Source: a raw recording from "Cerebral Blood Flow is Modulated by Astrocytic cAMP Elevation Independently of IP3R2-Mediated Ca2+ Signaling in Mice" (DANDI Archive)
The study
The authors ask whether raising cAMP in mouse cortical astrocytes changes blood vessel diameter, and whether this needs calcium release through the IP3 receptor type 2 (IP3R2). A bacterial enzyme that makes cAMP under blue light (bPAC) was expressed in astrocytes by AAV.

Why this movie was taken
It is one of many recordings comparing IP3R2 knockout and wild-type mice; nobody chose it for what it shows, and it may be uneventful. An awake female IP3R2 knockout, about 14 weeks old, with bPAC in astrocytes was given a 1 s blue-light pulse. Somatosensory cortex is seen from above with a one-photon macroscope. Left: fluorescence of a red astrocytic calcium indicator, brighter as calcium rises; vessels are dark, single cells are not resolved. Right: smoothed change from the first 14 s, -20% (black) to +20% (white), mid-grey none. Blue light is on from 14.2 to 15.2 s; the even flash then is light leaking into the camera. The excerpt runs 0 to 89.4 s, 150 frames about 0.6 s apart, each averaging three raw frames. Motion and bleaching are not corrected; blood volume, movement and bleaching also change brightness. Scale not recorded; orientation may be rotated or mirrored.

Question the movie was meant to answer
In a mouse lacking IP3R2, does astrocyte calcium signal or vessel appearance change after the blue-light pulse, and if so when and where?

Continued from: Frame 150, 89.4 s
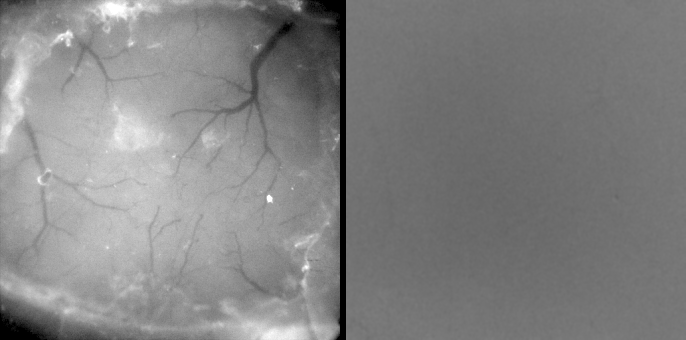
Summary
Astrocytes fill the cortex with fine processes and wrap its vessels, so their calcium indicator gives a pooled glow crossed by dark, blood-filled vessels. Receptor-driven calcium release in astrocytes largely needs IP3R2, which this mouse lacks; bPAC bypasses receptors and should make cAMP directly under blue light, although nothing here reports cAMP.

Before the pulse, the cortex varied by about one percent, partly in step with vessel contrast, with no local calcium event. From 14.4 to 15.0 s, leaked blue light masked any response. Afterwards the central and lower-left cortex was four to five percent above baseline at 15.6 s, rose slightly further in the dark to five to six percent at 16.8 to 17.4 s, and faded to about one percent or less by 21.6 s. The vessel opposite the large trunk darkened briefly at 16.2 to 18.0 s, and surface vessels then paled together at about 21 to 23 s.

The central cortex next dipped, reaching about two and a half percent below baseline at 33 s, hovered near two percent below with repeated recoveries, and ended near three percent below. Surface vessels lightened and darkened together, notably at 28.8, 42.6, 51.6, 55.2 and 87.0 s, each time reversing without visible change in width. Blood-volume swings probably explain most of this, over some bleaching; movement was too small to matter.

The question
The movie answers this only partly. Signal over the central and lower-left cortex rises after the pulse and peaks about two seconds after light-off. It could include an astrocyte calcium rise that does not need IP3R2. Photoactivation of the indicator may contribute, but it should not grow in darkness. The frames at 14.4 and 15.0 s are masked by leaked light.

One vessel darkens briefly, as if holding more blood, but no width change is measurable, and no later local calcium rise or sustained vessel change is evident, as 27.6, 63.0 and 89.4 s show. Small calibre changes, single-cell signals and later responses could be missed. A wild-type recording from the same dataset shows a larger and longer brightening, but one animal of each kind, without a no-bPAC control, cannot show what losing IP3R2 changed.

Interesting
1. The brightening grows after the light is off, here and in another recording of this mouse, two other knockouts and one wild type. Purified R-GECO1 loses its photoactivation with a half-life below 1 s (PMC3586699), and mRuby-based red indicators do not photoswitch (PMC4846379), but the indicator used here is not named. Calcium entering astrocytes is moderately likely to contribute. The same pulse in mice with the indicator but no bPAC, and in mice with a calcium-insensitive red protein, would test this.

2. The vessel opposite the trunk darkens within about a second of light-off, then all surface vessels pale. cAMP-driven dilation is possible, but blue light alone can dilate cortical arterioles (PMC5290324), and spontaneous swings recur later. Confidence is low to moderate. Diameter measurements with a vessel dye, and the pulse without bPAC, would separate these.

3. The central cortex settles below baseline within about 18 s of the pulse, faster than its later drift; the other knockout recordings also dip. Loss of indicator to the blue pulse, more blood or lower resting calcium could each contribute. Recordings without the pulse, with haemodynamic correction, would show whether the dip follows stimulation.

